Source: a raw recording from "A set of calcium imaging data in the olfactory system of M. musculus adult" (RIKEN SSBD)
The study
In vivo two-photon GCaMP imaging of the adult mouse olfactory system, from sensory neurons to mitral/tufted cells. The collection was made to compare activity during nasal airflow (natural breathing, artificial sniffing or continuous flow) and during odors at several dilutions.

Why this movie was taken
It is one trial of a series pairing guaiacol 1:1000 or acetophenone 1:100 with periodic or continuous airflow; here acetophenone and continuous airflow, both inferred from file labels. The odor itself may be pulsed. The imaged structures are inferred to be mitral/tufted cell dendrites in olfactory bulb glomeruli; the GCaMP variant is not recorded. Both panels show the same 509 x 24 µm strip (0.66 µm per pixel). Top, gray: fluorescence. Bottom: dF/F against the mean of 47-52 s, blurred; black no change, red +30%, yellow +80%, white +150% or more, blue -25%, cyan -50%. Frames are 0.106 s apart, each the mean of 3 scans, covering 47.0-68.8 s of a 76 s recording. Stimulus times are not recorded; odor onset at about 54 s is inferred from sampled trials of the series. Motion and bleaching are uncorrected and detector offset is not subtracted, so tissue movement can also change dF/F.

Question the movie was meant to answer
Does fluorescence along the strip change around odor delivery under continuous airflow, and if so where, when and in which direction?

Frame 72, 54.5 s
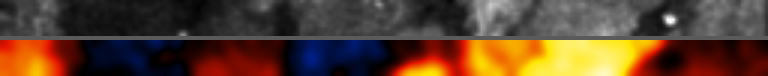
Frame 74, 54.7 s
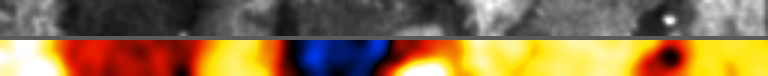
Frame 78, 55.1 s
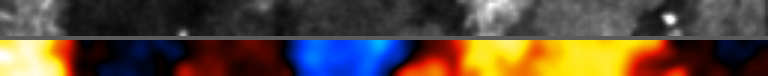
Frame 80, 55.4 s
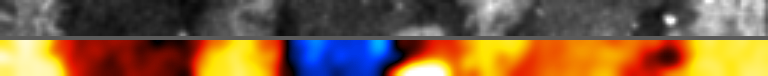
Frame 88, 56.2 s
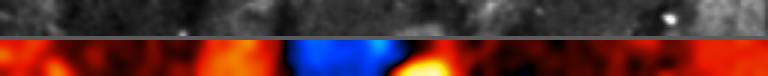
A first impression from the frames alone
Response latency predicts fate: glomeruli recruited first stop following the drive and go silent, while those recruited about 0.1-0.2 s later keep bursting. Seen: at 54.5 s the narrower glomerulus, early responder and far-end neuropil are already 45-115% up, while the tufts beyond the bright spot, the fibrous region and the dark tissue are barely active. The three early ones give one large, slowly fading response, lose the 0.6 s rhythm and end below baseline. The three late ones burst ten times with little loss. Established: short latency often marks high receptor sensitivity, and strongly driven sensory neurons can adapt or enter depolarization block. Inference: at 1:100 the most sensitive inputs may overload, so the late odor representation is carried by less sensitive glomeruli. The small area beside the narrower glomerulus is an exception, being early yet still pulsing, so latency alone is not the rule.

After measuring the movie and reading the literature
Some fast-responding odor glomeruli fade and go quiet
In one mouse, three of seven odor-excited bulb structures answered a strong odor early, nearly stopped following its pulses and stayed dim for over 8 seconds, while four kept pulsing; a fourth equally early structure kept pulsing too, so reaction speed alone does not decide.

Cause could not be tested here: there is no dilution series, no imaging of sensory terminals and only one field in one animal.

What is seen is clear. Of seven structures excited by acetophenone, three (far-end neuropil, narrower glomerulus, early responder) give one large response, fade over about 2-3 s, and end 27-44% below baseline; four keep pulsing to the tenth pulse. A trace of rhythm remains in the three, so they are nearly rather than wholly silent. The gray and color panels agree on the split. Drift, bleaching and saturation do not explain it; gamma and black level alter its size only.

The same three are silenced in the one other acetophenone trial and in none of three guaiacol trials, where the early responder follows the pulses. That structure is therefore able to follow; the far-end neuropil hardly responds to guaiacol and remains untested.

The rule that latency predicts fate is overstated. The three silenced structures rank first, second and fourth of seven; the third, the small area beside the narrower glomerulus, keeps pulsing. Latencies form a continuum, and the far-end neuropil leads the fibrous region by about 0.03 s, less than a third of a frame made of three averaged scans. In guaiacol the correlation is absent or weak. The late fibrous region fades in the second acetophenone trial. A better separator, found after the fact, is whether fluorescence falls between the first pulses, but it fails for that fibrous region and for the narrower glomerulus under guaiacol.

With periodic airflow, the rhythm present before odor shrinks most in the three silenced structures, to near the noise floor in two; the early responder starts to recover, and the fibrous region and bright glomerulus lose part of theirs. Losing airflow drive as well as odor drive fits adapted or blocked receptor neurons, my best guess. Inhibition within the bulb is a close rival: the bright glomerulus is suppressed from odor onset, and the narrower one is suppressed by guaiacol after a weak response, which overload does not explain.

The nearest paper I opened reports weaker output of sensitive mitral/tufted glomeruli at high concentration, through inhibition. Peripheral adaptation at high concentration is also reported (citing Lecoq 2009, which could not be opened). What is left as new is narrow: selective loss of pulse following in three of seven neighboring structures, repeated in two trials. The likely source paper could not be opened and may already plot it.

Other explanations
1. Inhibition inside the bulb (about 35%). For: D is suppressed from onset in trial 89; F gives a weak guaiacol response and then suppression; PMC11908152 explains weaker output of sensitive glomeruli by inhibition. Partial loss of airflow rhythm in C and D also fits broad inhibition. Against: E pulses throughout, and loss is deepest in the three strongly excited structures. Test needed: terminal imaging or blocked inhibition; cannot be run.

2. Block or synaptic depletion in mitral/tufted cells (about 7%). Fits plateau then silence; untested. Fluorescence below baseline argues against long-lasting high calcium.

3. Imaging or processing artefact (about 3%). Drift under 1 px, spot brightness +3%/-4%, no repeated frames, 0.03% saturated pixels. Gamma and black level change dF/F size but cannot create pulsing in four structures and not in three; the color map gives the same split. Three-scan averaging (0.106 s) can bias or reorder small latencies, so the A-C and E-A orders are the least secure. The excerpt ends at 68.8 s and hides recovery.

4. Latency as the rule (low). Latency correlates with following across columns (0.82 and 0.88 in the two acetophenone trials), but 0.13, 0.33 and -0.04 in guaiacol. E is early and follows; G is earlier than F, H and D in guaiacol trial 93 and follows.

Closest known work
Nearest opened: PMC11908152 (passages read). Mitral/tufted glomeruli in awake mice; more sensitive ones show larger drops at high concentration, attributed to inhibition. Same: weaker output of sensitive glomeruli. Differs: concentration curves, which the authors say are not rapid adaptation; no pulse following or latency in the passages read.
- PMC4585128 (passages read): after 30 s odor, glomerular responses drop through receptor-neuron adaptation. Differs: uniform across response sizes, not selective.
- Lecoq et al. 2009, PMC6666444 (tried, not available): known only through PMC4585128, which says fast adaptation at high concentration in rats is peripheral. Probably closest on mechanism.
- PMC7198493 (passages read): OMP-lacking receptor neurons are silenced by repeated odor or mechanical stimuli. Similar mechanism; mutant neurons in tissue.
- PMC5684307 (passages read): earliest glomeruli assumed most sensitive; no later silencing in the passages read.
- PMC4672005 (passages read): adaptation shifts mitral/tufted responses like a 3-10-fold lower concentration.
Left as new: selective loss of pulse following, and weakened airflow rhythm after odor, in 3 of 7 neighboring structures in two trials.

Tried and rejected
- Latency as sole predictor: contradicted by E, by C in trial 92 (late, then peaks 1.77 to 0.01, gray) and by G under guaiacol.
- First-pulse size: weaker (rho -0.71 and -0.41 in acetophenone trials), and E has the largest first peak yet follows.
- Column correlations as independent evidence: about seven structures, so pseudoreplication.
- First-cycle fall as general rule: rejected, fails for F under guaiacol and C in trial 92. H under guaiacol falls 0.56 and still pulses.
- H latency in trial 92: unusable, pre-odor airflow pulsing crosses threshold.
- Gray-panel dF/F as true size: rejected after comparison with the color map.
- My earlier wording that airflow rhythm is lost in exactly three structures: narrowed, since C and D also lose part and G recovers.

